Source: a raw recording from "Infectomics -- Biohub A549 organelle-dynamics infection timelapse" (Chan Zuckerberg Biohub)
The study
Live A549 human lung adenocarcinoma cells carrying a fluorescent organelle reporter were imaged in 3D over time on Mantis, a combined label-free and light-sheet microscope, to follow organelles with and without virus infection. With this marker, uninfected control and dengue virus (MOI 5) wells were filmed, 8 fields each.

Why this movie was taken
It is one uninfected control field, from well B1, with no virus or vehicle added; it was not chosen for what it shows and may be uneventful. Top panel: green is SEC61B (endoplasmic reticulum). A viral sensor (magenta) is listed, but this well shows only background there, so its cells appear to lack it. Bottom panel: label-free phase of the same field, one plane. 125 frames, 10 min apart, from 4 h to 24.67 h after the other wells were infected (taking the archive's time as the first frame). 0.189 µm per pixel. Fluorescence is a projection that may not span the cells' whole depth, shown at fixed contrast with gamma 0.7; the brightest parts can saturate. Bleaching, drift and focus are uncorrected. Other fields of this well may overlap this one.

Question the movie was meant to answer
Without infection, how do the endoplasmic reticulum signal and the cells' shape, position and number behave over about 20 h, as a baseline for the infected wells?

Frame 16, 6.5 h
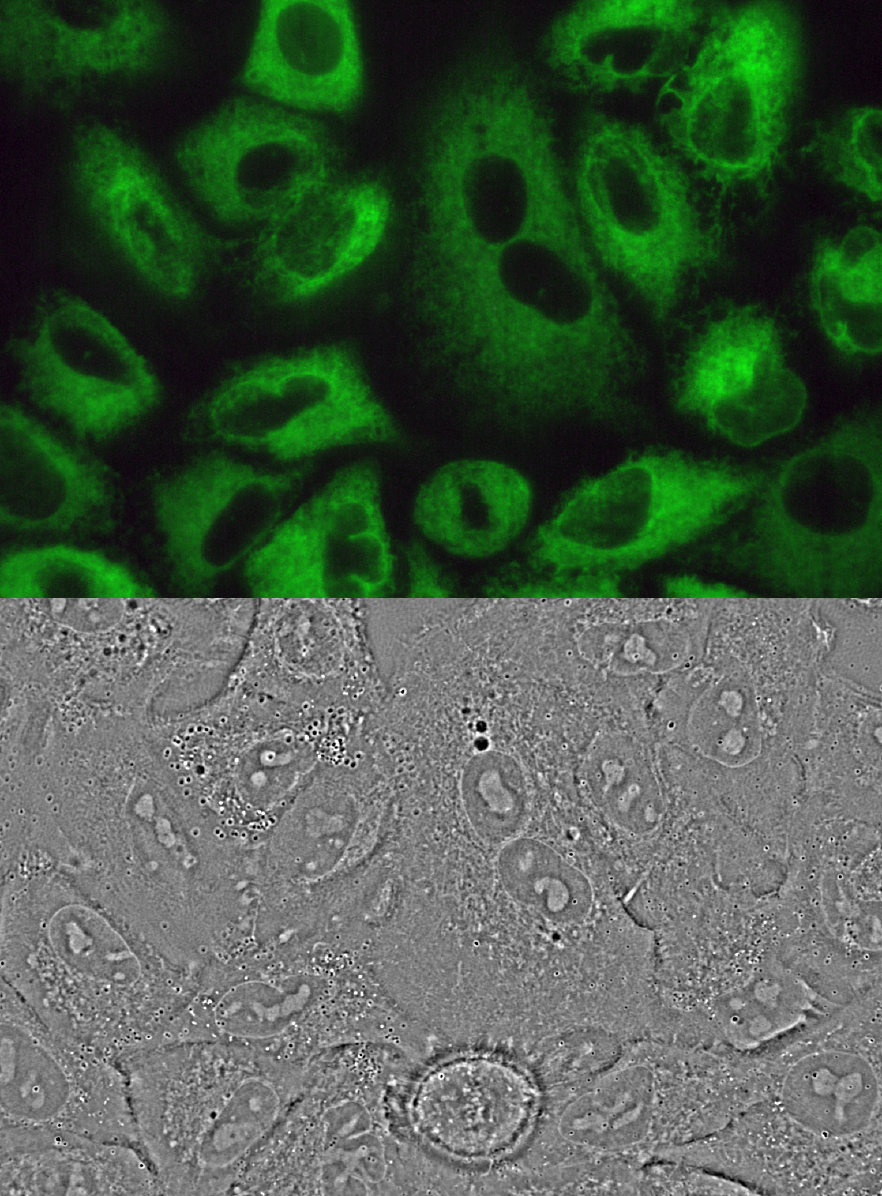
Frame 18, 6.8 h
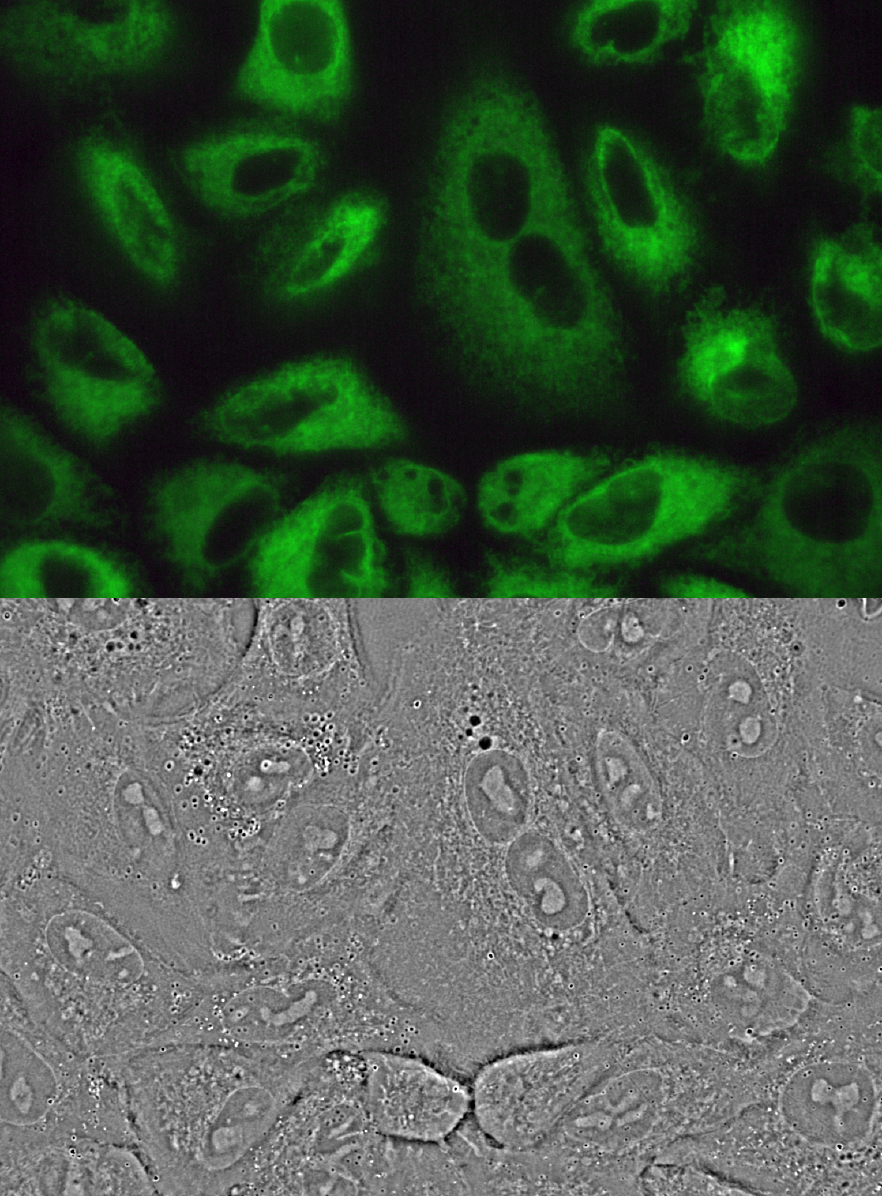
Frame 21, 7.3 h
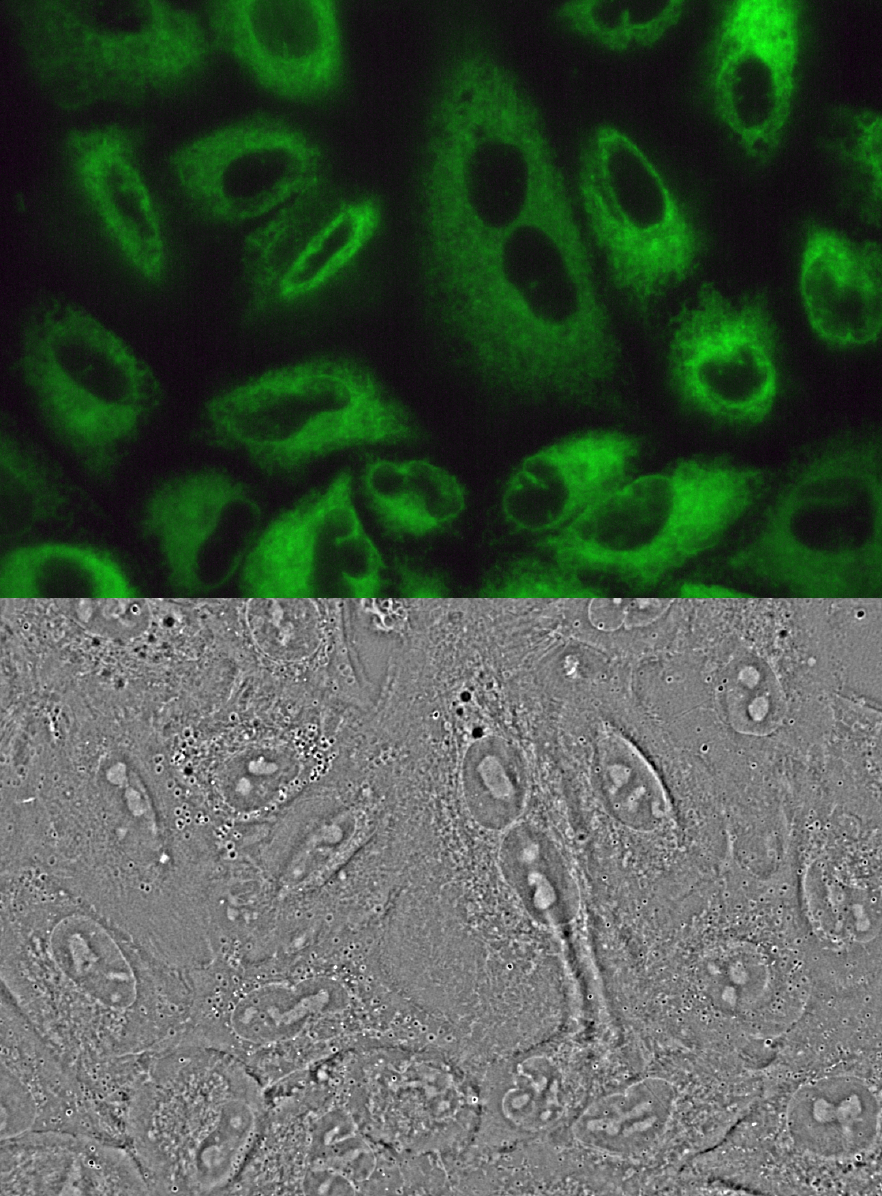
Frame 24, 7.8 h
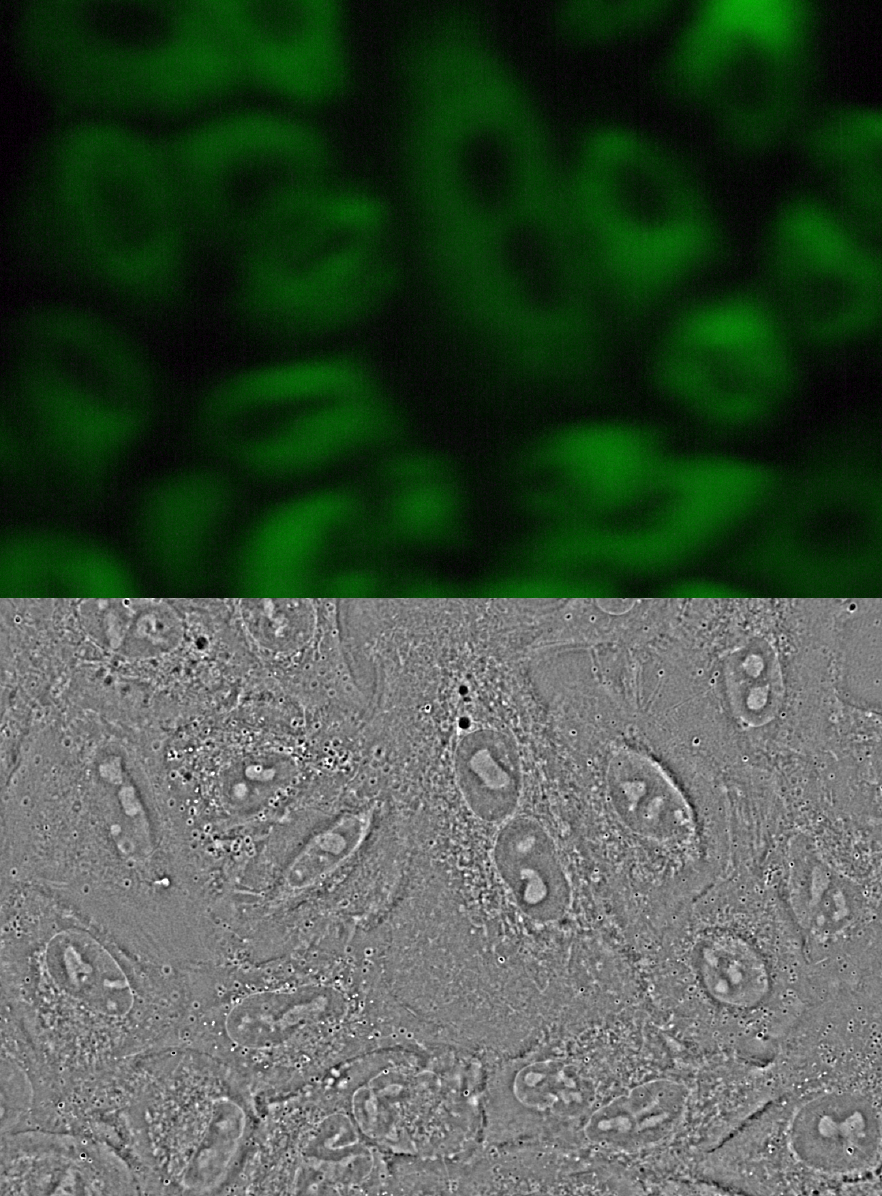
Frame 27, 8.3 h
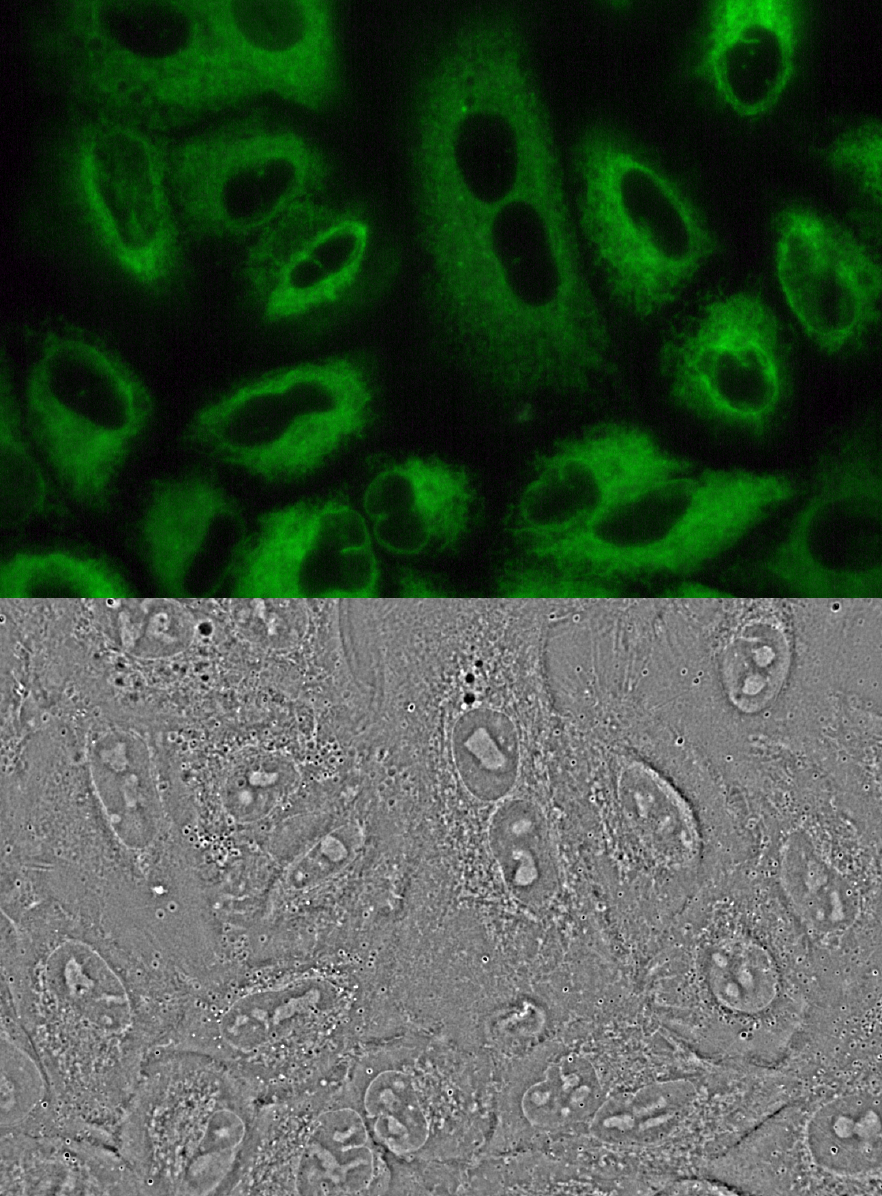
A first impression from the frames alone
Sister nuclei both re-form as several compartments but differ for hours in how they lose their envelope folds. At 6.8 h each daughter has several small ER-free compartments, which run together by 7.3-7.5 h with SEC61B spurs left inside. One sister smooths to an oval by about 8.3-9.5 h. The other deepens its cleft to nearly two lobes (9.0-11.7 h), then becomes a notched oval from 13.0 h. The sisters share the same mitosis, so the difference must arise at or after division. Inference: unequal chromosome clustering, trapped membrane, or different spreading forces; the clefted sister stays small and round with massed ER, while the other flattens. The delayed deepening suggests that mechanical reshaping adds to the mitotic defect.

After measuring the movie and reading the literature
Sister nuclei lose division folds at different speeds
In one division of an uninfected cancer cell, both new nuclei formed as several joined pockets, and one smoothed over about 3.5 to 5 hours while the other kept a cleft for about 6; clear lobed-versus-smooth sisters were seen in only 2 of 11 other divisions, and the cause is untested.

No 3D data and no chromatin or lamin label exist here, so the cause of what follows could not be tested. One sister pair was tracked.

In this uninfected field the lower-centre cell divides at about 6.7 h. The SEC61B marker outlines the rebuilt nuclei: at 6.8 h each daughter has several separate ER-free pockets, which join within about 20-50 minutes and leave membrane spurs inside.

The sisters then differ. The left one carries one or two clefts until 12.8 h, nearly two lobes at times, then becomes a notched oval. The right one loses its folds gradually and is near the level of a smooth neighbour by 10-12 h. The deepest concavity was 3.0 against 2.3 µm at 8.0-8.8 h and 3.1 against 1.1 µm at 11.8-13 h. Against this, solidity in the same measurement hardly separates the sisters, depth ranges overlap between these times, and the left nucleus's sectioned area shrinks by about a quarter. A projection or plane effect could therefore have produced part of the difference, including the abrupt change near 13 h. It is unlikely to have made all of it, because the separate phase plane shows the cleft for about 4.5 h.

Of the first reading, the right sister did not smooth by 9.5 h. Late deepening of the left cleft is undecided: depth says no, the earlier solidity trace says yes. The left cell is compact in ER but has a broad flat skirt in phase. The mother nucleus was already two-lobed with a fold, which the reader missed; that may favour lobing in both daughters but cannot explain their difference.

In 11 divisions from two other control fields, in two wells, 2 clearly gave one lobed and one smooth sister, 1 gave kidney versus oval, 3 were arguable and 5 were alike. These are by-eye counts, and none was shown to last six hours.

The best description is ordinary, imperfect reassembly, with seams relaxing at different rates. That the lasting cleft is an original seam is inference: the nucleus turns while the ER image is blurred at 7.8 h, and two clefts are present later. Mechanical reshaping, loose or scattered chromosomes and inherited predisposition all remain open.

The record has no paper. Lobed nuclei arising at mitotic exit are known in perturbed cells: progerin, retained membrane, loose chromosome packing, misplaced or overstable microtubules. What is left is a sister-by-sister time course in one untreated pair: a good illustration, not a new finding.

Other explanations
(a) Plane, projection or rotation makes the difference. Test: 3D, not available. For: L's section area falls by about a quarter, the shape changes abruptly at f54-58 near a drift jump. Against: cleft seen in the ER projection and in the phase plane for about 4.5 h. About 15% as the whole explanation; likely part of the fluctuation.
(b) Mechanical reshaping in G1 (ER mass, centrosome, spreading). Test: cytoskeleton or spread-area data for both sisters, not done. For: the nucleus wraps the ER mass at f20-23, and a check solidity falls later. Against: from f25 the cleft faces away from the ER mass and L has a wide lamella. About 30% as a contributor.
(c) Predisposition from the mother's two-lobed nucleus. Seen at f1-13; would explain lobing in both, not the difference. About 30% as a contributor, untested.
(d) Scattered or mis-segregated chromosomes in one daughter. Test: DNA label, absent. For: at f17-18 the left daughter has small ER-free holes apart from its main pocket, though these could be vacuoles. Against: the plate at f16 looks compact. About 25% as a contributor.

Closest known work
Nearest opened: PMC13327547 (passages): progerin-expressing cells become lobulated only after mitosis, seen live. Same timing; differs in being perturbed, with no sister comparison in the passages read.
PMC7773337 (opened, passages): membrane kept on mitotic chromatin by LAP1B deforms both daughter nuclei, live; differs in being forced and in both daughters.
PMC10041653 (opened, passages): PP6 loss loosens chromosome packing and gives misshapen nuclei and micronuclei; knockout.
PMC4350100 (opened, passages): YB-1 knockdown gives lobulated G1 nuclei through misplaced microtubules.
PMC7072206 (opened, passages): excess TPX2 gives doughnut nuclei from telophase.
Not opened: PMC8786303 (Ki-67 clustering review), PMC8491657 (programmed sister-nucleus differences in fly stem cells).
Left as new: only a sister-by-sister course of fold loss in one untreated A549 pair.

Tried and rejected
Solidity was tried and did not cleanly separate the sisters; R's masks are disturbed by its neighbour, so concavity depth with a smooth neighbour as floor was preferred, a choice made after seeing the masks. Automatic mitosis finders gave no usable list, so divisions were picked from contact sheets every 4 frames and some may be missed; the a check sheet was not followed up. Two later divisions in the main movie: the upper-left left a daughter with a septum-like line across its nucleus, the lower-left pair was smooth; neither measured. Checks failed on an import. My earlier draft counted 4 of 11 discordant pairs, said one pair stayed bilobed to f94, and rejected delayed deepening; all three were too strong.

